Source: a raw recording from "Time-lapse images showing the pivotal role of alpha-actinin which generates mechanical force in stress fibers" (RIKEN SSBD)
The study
The authors reduce the actin crosslinker alpha-actinin in mouse C2C12 myoblasts with an shRNA against all four isoforms (a knockdown, not a knockout) and compare them with cells expressing a non-targeting shRNA. The dataset holds confocal movies of myosin IIA and actin in stress fibers, FRAP of GFP-actin on a stress fiber, and 4-hour migration movies.

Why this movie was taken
It is one of a set of single-cell migration recordings of knockdown and control cells on fibronectin-coated glass or 2.3 kPa polyacrylamide gel, made so that the two cell types can be compared on stiff and soft surfaces. This one shows knockdown cells on the soft gel, seeded sparsely and grown overnight. Grey is phase contrast at 37 C and 5% CO2; there is no fluorescence. There are 25 frames, 10 min apart, from 0 to 240 min; 0.441 µm per pixel, field 353 x 265 µm. No stimulus or drug is recorded. The sharpest of 7 focal planes (2 µm apart) is shown throughout, with fixed contrast and no drift or background correction; bright halos can clip. Stationary blurred rings are probably out-of-focus material or optics, and a whole-field brightness change is probably instrumental (both inferred).

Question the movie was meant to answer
How do alpha-actinin knockdown cells move and change shape on a soft surface over 4 hours?

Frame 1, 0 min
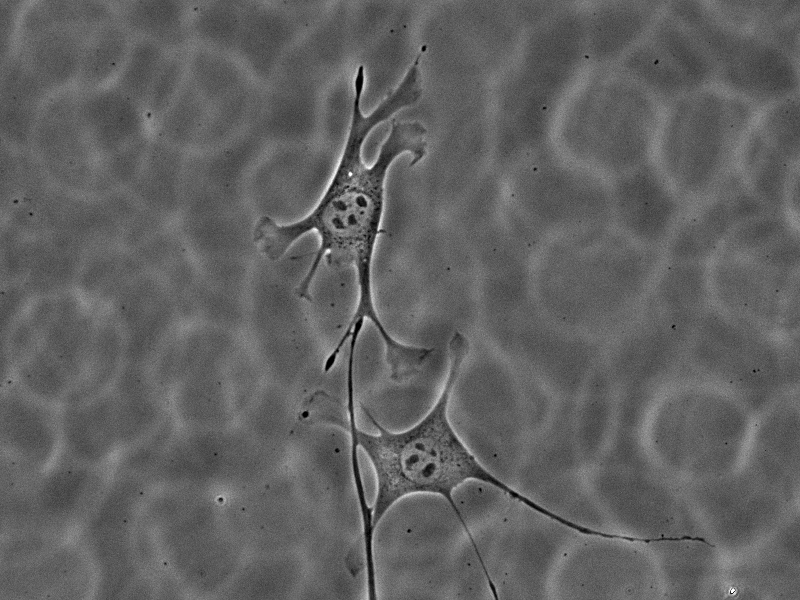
These are two mouse myoblasts crawling on a soft, fibronectin-coated gel. Such a cell normally advances by polymerising actin into flat lamellipodia, gripping fibronectin through integrin adhesions, and pulling on those grips with myosin II acting on actin bundles. Alpha-actinin crosslinks the filaments in those bundles and helps tie them to adhesions. With it reduced, and with a 2.3 kPa gel that resists pulling only weakly, the movie asks whether protrusion, traction and tail release still work together to move the cell.

Both cells are spread and multipolar, with no single front. The upper cell sends out arms in several directions, and several of them end in thin, ruffled fans, probably competing lamellipodia. The smooth, inward-curved edges between arms suggest a cortex under tension between adhesion sites, so some contractility probably remains. The lower cell trails a slender process roughly 110 µm long, perhaps a tail that has not let go. Dark, swollen tips on other processes are thicker cytoplasm, possibly retracting ends. Another thin strand runs between the two cells, and its owner is unclear. Both nuclei are intact, with prominent nucleoli, as in interphase. One frame cannot show direction, and without a control here these shapes cannot be credited to the knockdown.

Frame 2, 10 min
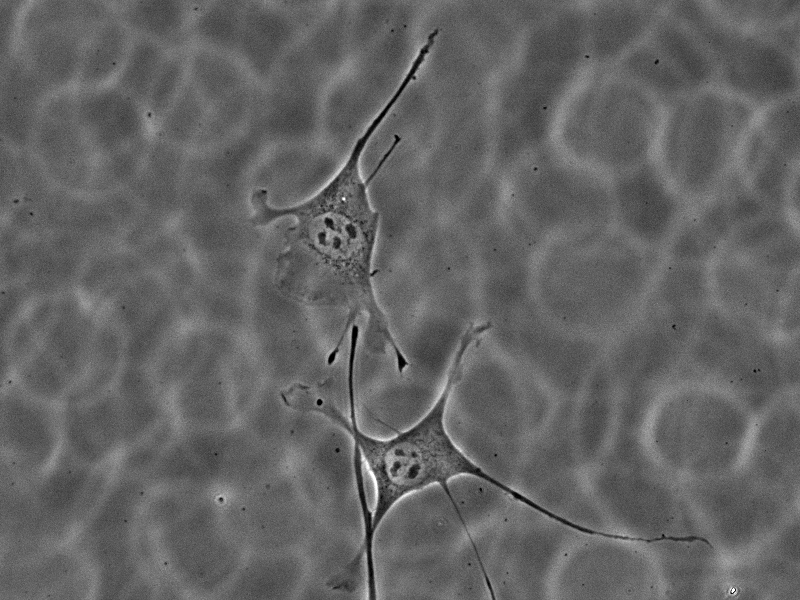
The upper cell is choosing a front. A broad, thin lamella has filled the gap between its left arm and its lower end, absorbing a small process there. The nucleus has moved about 11 µm toward that side and turned slightly. Probably Arp2/3-branched actin drives the new sheet while contraction draws in other arms, so neither fast protrusion nor body movement is abolished in this knockdown cell.

The competing arms have mostly lost. The top arm with the swollen tip is gone, and two fans have narrowed to stalks with dark ends, supporting the reading of such tips as retracting. The upper-right fan, however, has become a thick, straight cord whose tip lies several micrometres farther out, so it has not let go; it may be an anchored rear or still extending.

The lower cell's nucleus shifts about 7 µm left as its left fan advances, while its long process stays anchored at its tip. The strand between the cells now ends clear of the upper cell, arguing against its belonging to that cell.

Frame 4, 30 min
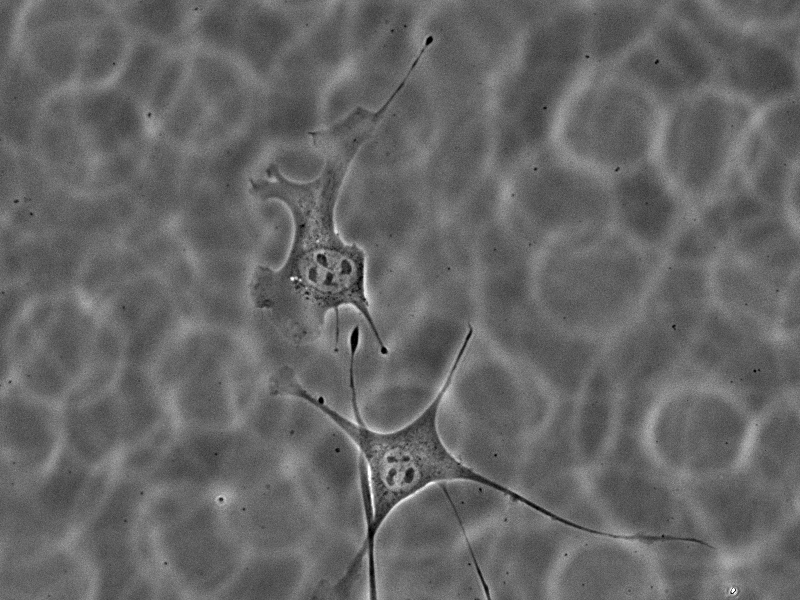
The upper cell has not settled on one front, so my claim that its competing arms had mostly lost was premature. The lower-left lamella keeps advancing, and the nucleus follows it by about 15 µm, slowing from about 11 µm in the first 10 min to about 5 µm in the next, so protrusion and body movement stay coupled here but body movement is losing pace. Meanwhile a bulge on the opposite cord has spread by 30 min into a second thin, angular lamella. The cell is now drawn out between two protrusive ends, probably because contractility or membrane tension is not suppressing the second one, and the opposing pull could be what slows the nucleus.

Beyond this new sheet, the cord has thinned to a thread with a bulb at its tip, which slipped back only about 5 µm. That fits an anchored tail losing cytoplasm while its adhesion holds. The shorter process beside it retracted fully within 10 min, so the cell can still release some attachments.

The lower cell moves only about 4 µm. Its left process forks and re-spreads, its upper fan collapses to a stalk, and its long tail stays attached. The strand between the cells thins behind a swollen tip and probably belongs to a third cell outside the field.

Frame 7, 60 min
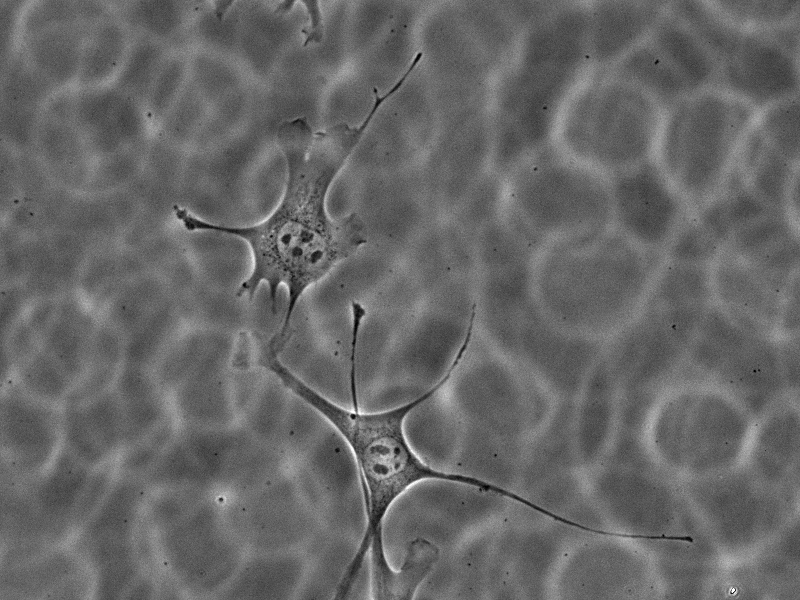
The upper cell repolarises and backs away from its neighbour. Its nucleus first continues toward the lower left, then turns upward, travelling roughly 8-9 µm every 10 min. By 50 min its lower margin has met the lower cell's left fan. By 60 min that margin has drawn into short, pointed strands, probably retraction fibres at remaining adhesions, and its left fan has collapsed to a ruffled stalk. New lamellae now occupy the top and right. Contact inhibition could explain the reversal, but the nucleus was already turning by 50 min and competing fronts could do the same.

The upper cord was not a simple dying tail, as I proposed: its tip re-spread into a forked fan by 40 min, then thinned again.

The lower cell does not recoil from the contact; it advances about 8 µm toward it. About half of that comes by 40 min, when a thin tether running from its lower edge out of the field gives way and its far part begins to withdraw, so lost counter-tension may have helped. Its long tail holds until 50 min, then its tip slides inward about 10 µm, so rear release has begun. Delayed release is visible here, but without controls it cannot be credited to the knockdown.

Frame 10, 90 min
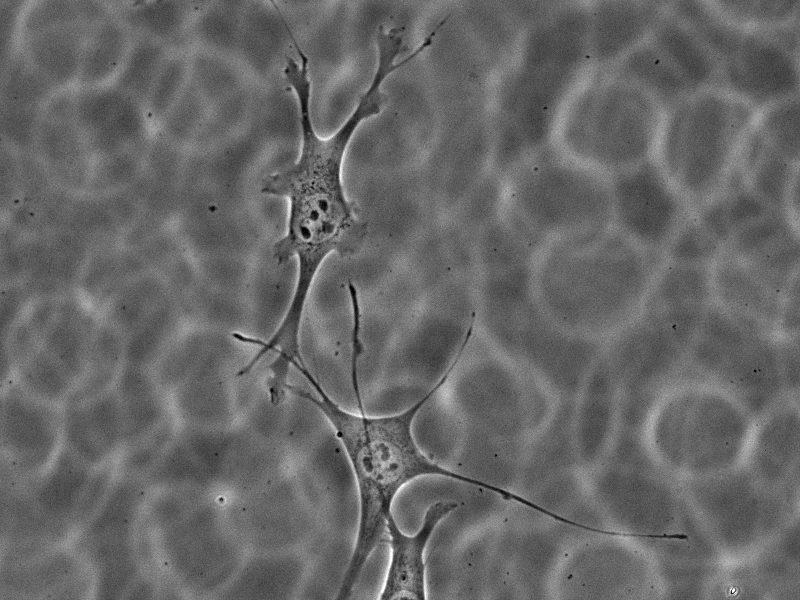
The upper cell stretches into a spindle, and its body movement then stalls between opposing ends. Its nucleus moves away from the neighbour at about 6 µm per 10 min until 80 min, lengthening as the body narrows, then stops and widens by 90 min as new lamellae open on both flanks. The left arm retracts by 70 min, leaving a beaded thread and then an isolated speck, probably torn-off membrane or cytoplasm. So rear release works here, at least in part by breakage.

The upper-right arm keeps extending, but the lower end also re-spreads and crosses the lower cell's left arm, which weakens contact inhibition as the explanation for the reversal. The upper-left arm thins after meeting a process from above.

The lower cell barely moves, and its tail tip slips only about 2 µm, so the rear release I reported has stalled. A third cell's body enters from below, supporting it as owner of the strand, whose tip has advanced about 9 µm.

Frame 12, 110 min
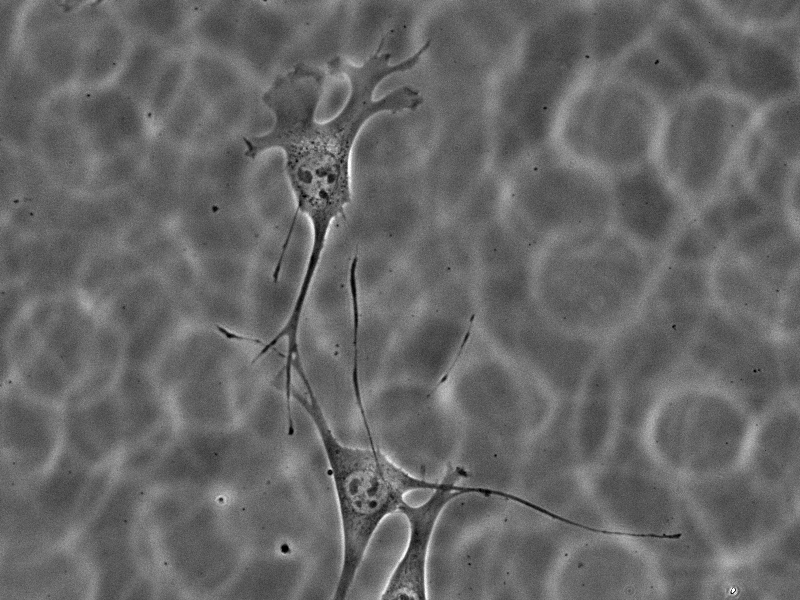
The upper cell breaks its stalemate and becomes a cell with one front side and one tail. Flank lamellae still compete at 100 min, when the nucleus has moved only about 3 µm; by 110 min a broad sheet fills the upper-left gap, encircling an opening beside the right arm, and the nucleus has jumped about 15 µm toward it. In the same 10 min the lower end narrows into a long tail and its fan collapses to threads. So body movement resumes only once one side dominates. Branched actin probably drives the sheet while contraction empties the rear. The outermost branch of the upper-right arm that I said kept extending has withdrawn about 15 µm, although a side branch advances a small fan.

The lower cell breaks its upper-right arm by 100 min, abandoning a beaded strand still fixed to the gel. Its nucleus then lies about 9 µm farther down, and about 6 µm more by 110 min, fitting recoil after lost tension, though traction could itself have snapped the arm. The long tail slips only 2–3 µm.

The probable third-cell strand advances about 10 µm despite a swollen tip at 100 min, so such tips need not mean retraction.

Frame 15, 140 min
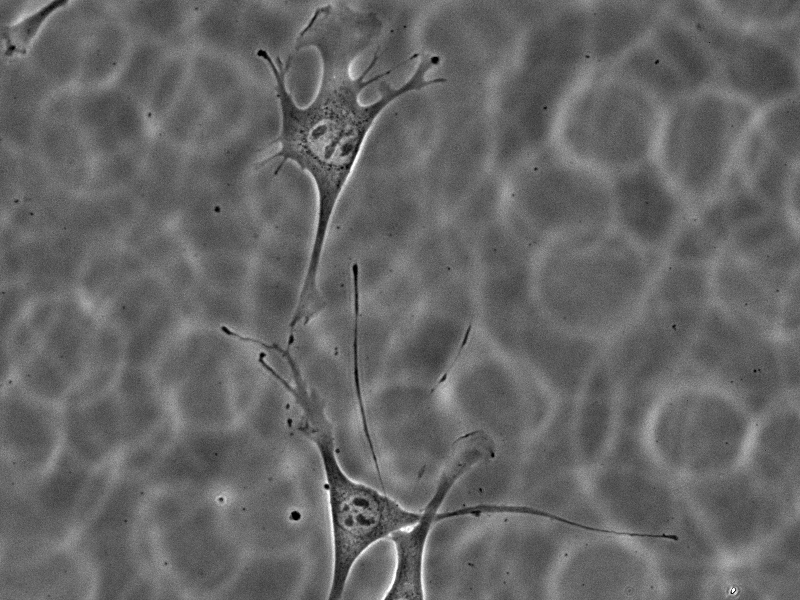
The upper cell keeps moving away from its neighbour, about 17 µm in 30 min, but its leading lamella does not last. The broad sheet I called its front narrows to an arm by 130 min, then to a stalk with a swollen tip at 140 min. A new lamella spreads between the two flanks, and the left arm opens a fan only to collapse to threads. So the front side persists while individual protrusions turn over, probably by competition.

At its rear, the lowest tail branch breaks into beads left on the gel by 130 min. The shortened tail ends in a small ruffled fan by 140 min, so the rear can still protrude.

The lower cell drifts about 10 µm down while its long tail stays anchored, now slipping about 2 µm. The third cell's broad arm advances about 18 µm across it, whereas its probable strand extends until 120 min, then retracts about 9 µm. Opposite ends of one cell probably behave independently. Another cell's process enters at the edge of the field, roughly 90 µm from the upper cell and without touching it.

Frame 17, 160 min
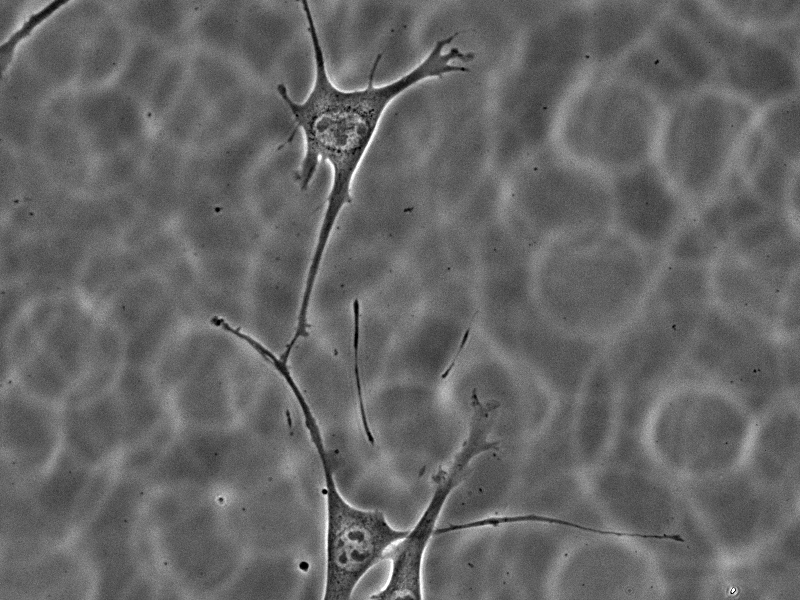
The upper and lower cells probably now pull against each other. The upper cell's rear fan condenses by 150 min into a cord meeting the lower cell's arm. By 160 min both are straight, the lower cell's side branch has been absorbed, and the junction has shifted about 7 µm toward the lower cell. Phase contrast cannot distinguish cell-cell adhesion from overlap.

The upper nucleus advances about 7 µm, then nearly stops and widens. Drag from the tail or opposing arms could explain this. The nuclear interior offers another reason: by 160 min the nucleoli, sharp and dark until 140 min, are fading into a coarse, mottled nucleoplasm inside a clear outline, as when chromosomes condense in prophase. The front sheet collapses into a cord that runs out of the field and the left arm shortens by about 18 µm, while the right arm extends, fans and forks, so protrusions keep turning over.

The lower nucleus moves about 5, then 10 µm downward. The faster step coincides with breakage of the long strand, again fitting recoil. The strand's severed end lies above the lower cell's shoulder, so my third-cell assignment is now doubtful. The anchored tail holds.

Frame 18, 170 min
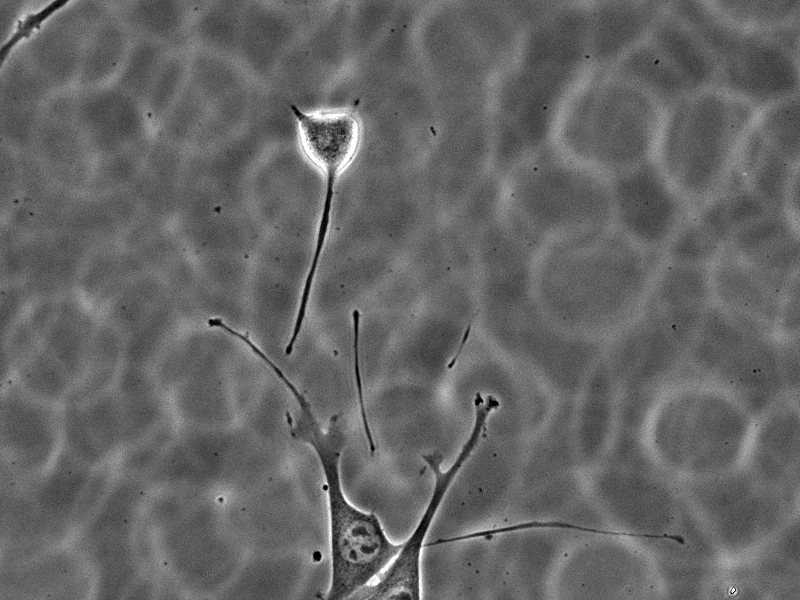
The upper cell abandons spreading and contracts into a compact, refractile body. Within 10 min its left and right arms shrink to short stubs, the right fan withdrawing roughly 50 µm, and the front cord that reached past the field edge is gone. Its body, now about 25 µm across and thick enough for a strong halo, hides the nucleus. Front adhesions probably let go together while cortical actomyosin drew the cell inward, so substantial shape contraction remains possible.

Mitotic rounding is the likeliest cause, because the nucleoli were already fading into a mottled nucleus at 160 min, and in other cells CDK1–cyclin B1 dismantles focal adhesions at mitotic entry (PMC9106588). Chromosomes are not visible in the rounded body, so collective detachment or early death is not excluded. The body shifts only about 6 µm, arguing against simple recoil along the tail.

The tail persists as a dense cord about 80 µm long, its tip now clear of the lower cell's arm. The lower nucleus moves only about 3 µm, weakening my tug-of-war interpretation, while small lamellae reopen on its arm. The third cell's fan collapses to a dark tip as a side fan opens. The severed strand does not shorten; it slides about 5 µm toward its cut end.

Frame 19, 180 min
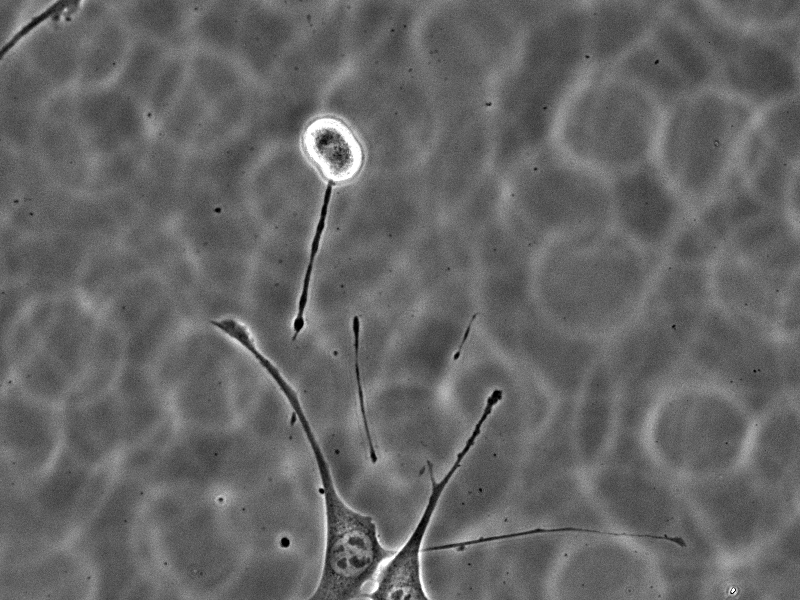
[180 min] The upper cell completes its rounding. The last front stubs are absorbed, leaving a smooth, strongly haloed ovoid without spread lamellae. Its centre shifts only about 4 µm, toward the tail, so loss of adhesion and cortical contraction still explain this better than migration. The smooth outline, without visible blebs, makes mitotic entry somewhat more plausible than apoptosis. The slight waist and paler central band are not enough to call division, because no chromosomes can be resolved.

The tail is also being drawn in. It shortens by about 14 µm as its tip slips toward the body, becoming beaded with a swollen end and a short trailing thread. Rear adhesion is therefore weakening, and membrane tension may be pearling the thin cord.

The lower cell's arm reabsorbs its side lamellae but re-spreads at its far tip. Its nucleus nevertheless moves about 6 µm away from that front, and its long tail holds. The third cell's fan condenses into a beaded cord, although its tip advances about 5 µm, again showing that narrowing need not mean withdrawal.

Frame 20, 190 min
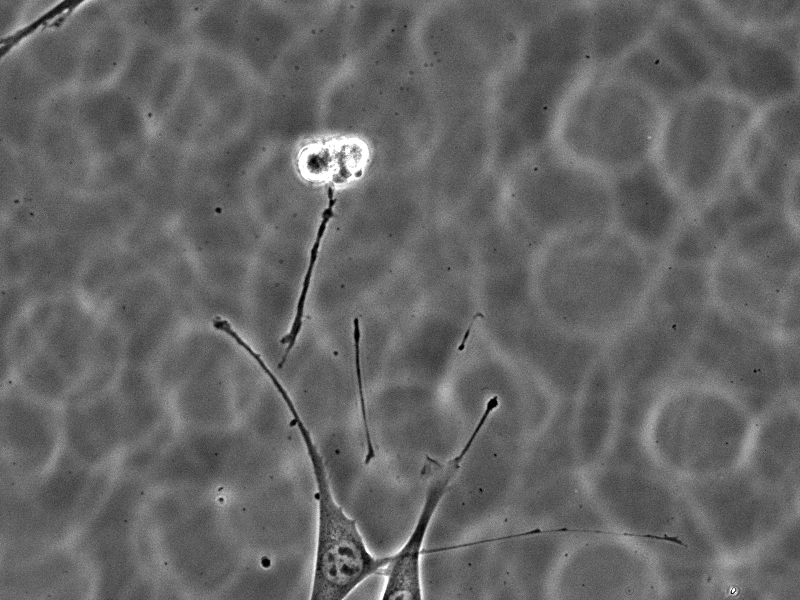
[190 min] The upper cell is probably dividing. Its smooth ovoid has become two adjoining rounded lobes, together about 32 µm across, with an indentation and bright seam between them, as expected if an actomyosin ring is pinching the cortex. This comes about 20 min after rounding, a plausible mitotic timing, so detachment or early death is now less likely. Still, the right lobe is irregular with small bulges, which could be cortical blebs of division or of apoptosis. Separate nuclei are not visible, and completed abscission cannot be judged. If this is cytokinesis, furrowing does not need normal alpha-actinin levels, although residual protein may contribute.

The lobes lie across the tail, which joins near their boundary. The tail's tip extends about 13 µm and opens a small side fan, so my reading of steadily weakening rear adhesion was premature: protrusion continues there while the body is rounded.

The lower cell's arm fan collapses to a swollen tip. The third cell's tip slips back about 4 µm as a new fan opens farther down its arm.

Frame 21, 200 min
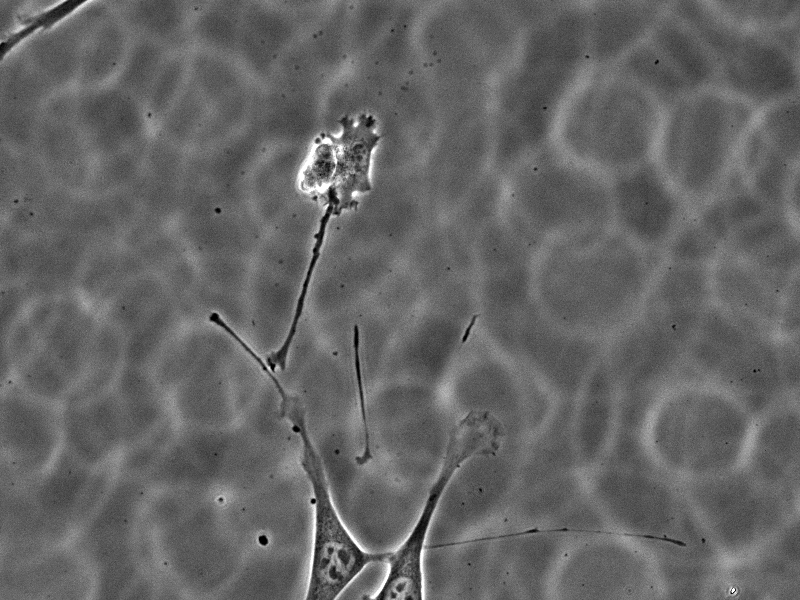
[200 min] The upper cell has very probably divided, and its daughters are re-attaching. The right lobe flattens from a refractile ball into a thin sheet about 40 µm long, with ragged, ruffled edges at its two ends. The left lobe remains thicker and haloed, behind a bright curved boundary. This spreading makes apoptosis unlikely. Integrin adhesions and branched actin are probably rebuilding as mitotic cortical tension falls, sooner in the right daughter. Dark, rounded contours could be reforming nuclei, but neither these nor abscission can be confirmed.

The tail persists through division, still joining near the boundary, so which daughter inherits it is unclear. Its tip opens into a small toothed fan meeting the lower cell's arm, showing that local protrusion and grip continue there.

The lower cell opens a new lamella midway along that arm while its far tip stays swollen, and its nucleus drifts about 4 µm downward. The third cell's dark arm tip re-spreads into a broad fan, so its collapse was reversible. The lower cell's long tail holds.

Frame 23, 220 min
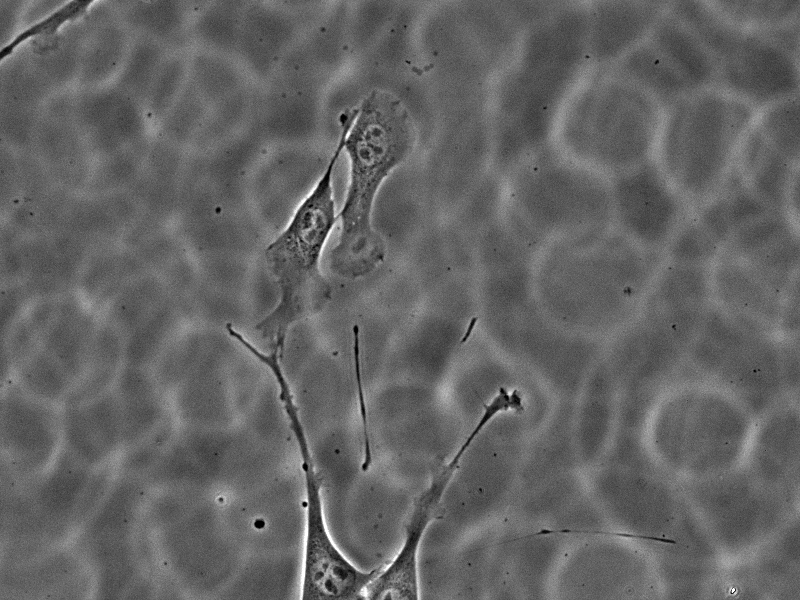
The upper cell has divided into two flat, nucleated daughters, which now pull apart. By 210 min each has its own nucleus with nucleoli, ruling out apoptosis as the cause of rounding and showing mitotic exit. Within the next 10 min the nuclei separate from about 19 to 43 µm. A thin process from the left daughter still touches the right one, so abscission is unconfirmed.

The left daughter inherits the tail. Its nucleus travels about 25 µm along it in 10 min as the cord fills into a broad, thin lamella. The persistent process probably offers ready-made adhesions that polarise this daughter. The right daughter's nucleus barely moves while lamellae spread at both ends, so its front is undecided. Neither spreading nor fast movement is abolished by the knockdown.

The tail meets the lower cell's arm, whose far tip withdraws about 8 µm. The lower cell's long tail thins and, by 220 min, is probably severed near the bodies, its far end still gripping: release by breakage again. The third cell's fan collapses to a dark, ruffled tip.

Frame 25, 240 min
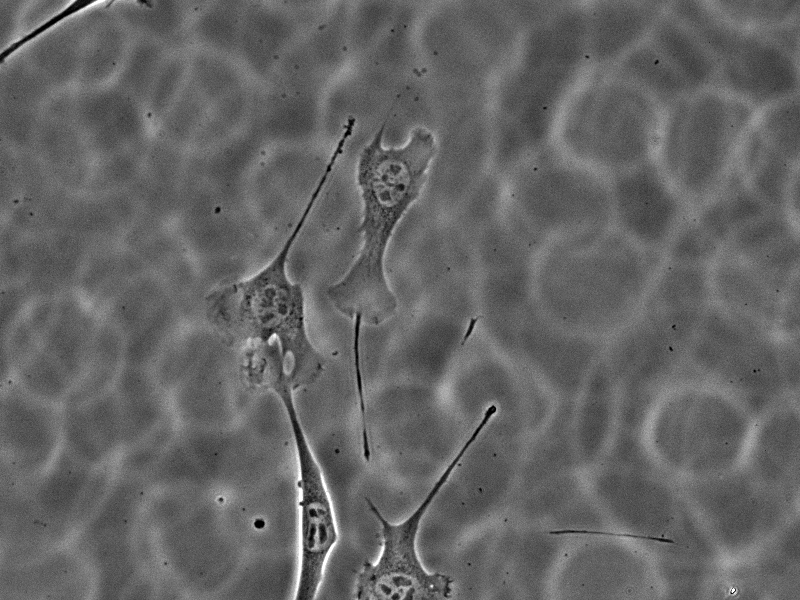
Division ends with both daughters migrating the same way, each with its own front and rear. The left daughter's nucleus runs about 33 µm along the old tail by 230 min, then only 7 µm as its lamella spreads over the lower cell's arm; contact or drag from its anchored, beaded rear process could slow it. That process loses touch with the right daughter by 240 min, so abscission is very probably complete. The right daughter, undecided at 220 min, now fans downward as its upper end narrows to a retraction fibre, and its nucleus advances about 8, then 11 µm.

The lower cell reverses its drift and moves about 18, then 7 µm toward the daughter. Its old tail, shortened at the near end but fixed at the far one, confirms the break. Yet the nucleus had not moved when the tail was already severed at 220 min, and the jump comes as the cell also parts from the third cell, so loss of either hold could have freed it. Its side lamella and the third cell's fan both appear and collapse within 20 min.

Over four hours, these knockdown cells protrude, divide and move, but often release rears late or by breakage. A control cell in a companion recording on the same gel also keeps a very long tail that thins and snaps, so breakage is not peculiar to the knockdown; whether it is more frequent cannot be judged here.

